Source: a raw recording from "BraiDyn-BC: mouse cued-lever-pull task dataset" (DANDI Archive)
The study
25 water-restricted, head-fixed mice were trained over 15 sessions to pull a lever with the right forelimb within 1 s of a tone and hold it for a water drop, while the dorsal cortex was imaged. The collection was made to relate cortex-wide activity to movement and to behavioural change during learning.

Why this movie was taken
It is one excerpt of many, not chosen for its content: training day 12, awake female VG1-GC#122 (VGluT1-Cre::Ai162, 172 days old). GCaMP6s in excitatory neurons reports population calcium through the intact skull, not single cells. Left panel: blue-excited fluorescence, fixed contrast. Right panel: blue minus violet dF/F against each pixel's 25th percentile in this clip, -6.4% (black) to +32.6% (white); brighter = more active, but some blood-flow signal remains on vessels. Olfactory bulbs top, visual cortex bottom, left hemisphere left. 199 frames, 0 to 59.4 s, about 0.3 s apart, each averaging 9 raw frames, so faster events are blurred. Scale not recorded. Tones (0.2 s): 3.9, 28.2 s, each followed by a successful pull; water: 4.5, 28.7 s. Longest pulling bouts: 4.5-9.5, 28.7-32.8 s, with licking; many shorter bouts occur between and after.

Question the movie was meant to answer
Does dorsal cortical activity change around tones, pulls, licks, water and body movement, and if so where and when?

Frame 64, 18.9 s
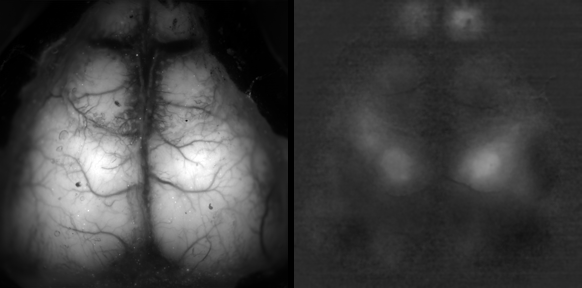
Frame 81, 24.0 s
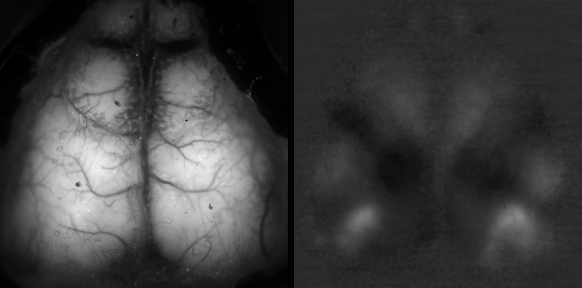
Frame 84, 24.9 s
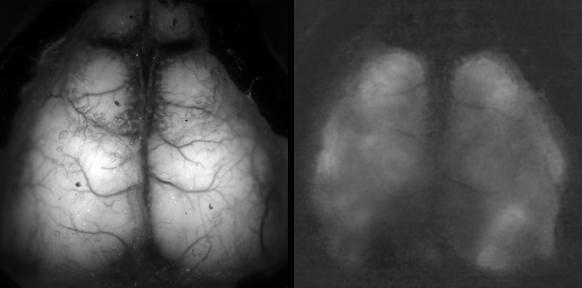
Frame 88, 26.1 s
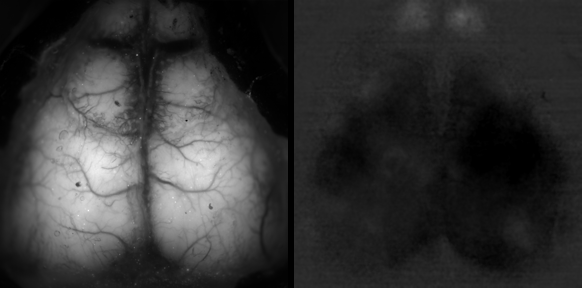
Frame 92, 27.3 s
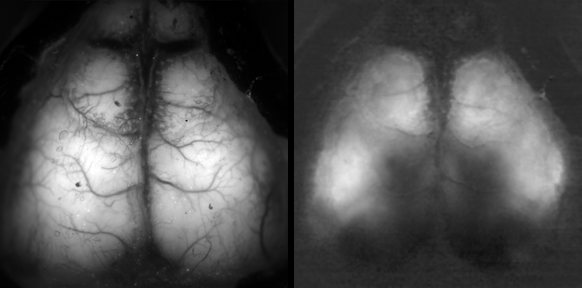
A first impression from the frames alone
Limb foci pair diagonally across hemispheres, and the diagonal reverses. At 18.6 s the left hemisphere has an anterolateral spot while the right is brightest at a more medial site; 32.1 s shows a similar arrangement. At 49.2-49.5 and 52.5 s it is reversed: the left focus is compact and medial, and the brightest right spot is farther lateral and anterior. If the medial site is hindlimb and the anterolateral site forelimb (inference; no map or scale), excitatory populations are representing a forelimb and the diagonally opposite hindlimb together. Quadrupeds lifting one forelimb are known to shift support onto a diagonal limb pair, so the pattern could mark alternating phases of lift and support. The notes treat limb activity mainly as a left-right bias.

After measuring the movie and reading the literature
Diagonal limb-area patterns are leftovers of mirror-image activity
In a few moments of this movie the leading limb-area spot differs between the two brain halves in a diagonal arrangement that later flips, but in all six one-minute clips checked the halves mostly mirrored each other and such mismatches were rarer than if the halves varied independently.

What could not be tested comes first: which limb each spot represents, and load under each paw. Limbs were not mapped, load is one uncalibrated channel and hindpaws are not tracked. The support-phase idea therefore has no direct test here.

The picture itself is real. At 18.3 s the left anterolateral and right medial spots lead; at 49.2-49.5 s the left medial and right anterolateral spots lead. The image shifts by at most 0.2 px, and raw blue fluorescence gives the same signs. At 32.1 and 52.2 s the left sites differ by only about 1%. Without centring, the first polarity is one event of 3 frames, the second 14 frames in 5 runs.

The pairing claim came out against. Diagonal partial correlations are -0.16 and -0.03, mirror sites 0.56-0.62. In 6 of 6 clips from 4 mice, hemispheres with opposed leading spots were rarer than in all 170 time shifts, and the hemispheric balances correlated positively. That says the hemispheres tend to match; for the main clip the bootstrap of diagonal partials spans zero, so I claim absence of positive pairing, not active avoidance. A 2% injected diagonal would have been obvious.

Several measurements lean the other way. The diagonal residual is slow and not noise. Some subsets have weakly positive diagonal partials, the largest 0.27 and 0.20, and in day 2's last third the diagonal nearly equals left-right bias. Around pulls, three of ten tests reach p 0.03 or below, uncorrected: both tests in rec_16130710, with approximate regions, and pull ends on day 2. The main clip reaches only 0.19 and 0.13. These shifts are under or about 1% and mostly in one direction, so they do not show alternation.

Could processing produce it? Each frame averages 0.3 s and GCaMP6s is slow, so alternation at stepping rate would be blurred away; my test covers slower changes only. The 25th-percentile baseline decides which spot looks brighter. Skull blur can inflate same-side correlation, residual blood flow the shared signal. Each clip is 60 s; main is from a 30-min session, so rarer events elsewhere are unseen.

I read these frames as brief inequalities within mostly mirror-image activity; their cause is untested. The nearest opened paper, PMC7179949, already printed a left-lower-limb/right-upper-limb widefield component and treated it as delocalised. The returned source-paper passages do not discuss this. Little remains as new. Limb maps, hindpaw video and paw loads would decide.

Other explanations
(1) Alternating lift/support phases: needs positive diagonal pairing (came out against) and a pull-locked sign. Pull test, 5 movies x onset/offset = 10 tests, shift null: main onset p 0.19, offset 0.13; but rec_16130710 onset 0 of 180 shifts as large (index down to -0.86%, 5 of 17 pulls positive), its offset p 0.03, and day 2 offset p 0.03 (-1.0%). These go against 'no pull relation': a small pull-locked LM+RA shift may exist in some sessions. It is one-directional, not alternating, and rec_16130710 ROIs are approximate. In the main clip individual pulls have both signs (7 of 18 positive). About 0.05.
(2) Rare real diagonal limb movements in single events: untestable here, not exclusive of the best explanation; about 0.06.
(3) Unilateral right-forelimb or left-right asymmetry plus unequal spread: not tested separately; could explain the pull-locked shift; about 0.1 as contributor.
(4) Motion, saturation, violet subtraction: unlikely, about 0.02.
(5) Fixed unequal gain or baseline: diagonal index against shared signal r -0.11, z-scoring leaves 1.6%; cannot explain a reversal, but the 25th-percentile baseline does set which site counts as brighter, hence 17 against 25 opposed frames.
(6) Both foci in one limb map: not excluded.

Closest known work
PMC7179949 (passages opened), nearest: mouse widefield SVD component joining left lower-limb and right upper-limb somatosensory regions, treated as delocalised and split by LocaNMF; also bilateral upper-limb activity at lever grab. Same: a diagonal pair of limb sites. Differs: static component, no reversal, no support claim. PMC6814845 (passages opened): paw stimulation gives contralateral then homotopic response under anaesthesia. PMC9671502 (passages opened): limb somatosensory cortex informative before self-initiated lever pulls; nothing on diagonal in the passages returned. PMC8805610 (passages opened): postural shift before reaching in cats; no diagonal passage returned. PMC7527236 (abstract only): diagonal limbs move synchronously in stepping rats. Mohajerani 2010, mirrored bilateral activity: title seen as a citation only. Left as new: only the count of opposed frames and the weak diagonal residual in this dataset, which is descriptive.

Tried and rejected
ICA within hemispheres gave mixed components, not usable as focus maps. High-pass, difference, low-pass and thirds (4 movies) revealed no dominant diagonal; the positive subset values are listed under best_explanation. Pull-locked averages with shift null in 5 movies: 3 of 10 tests at p 0.03 or below, uncorrected. This replaces my earlier statement that the pull-locked index had no consistent effect in any movie. An earlier statement that both polarities recur in three other movies was not measured when written; a check now supports it.

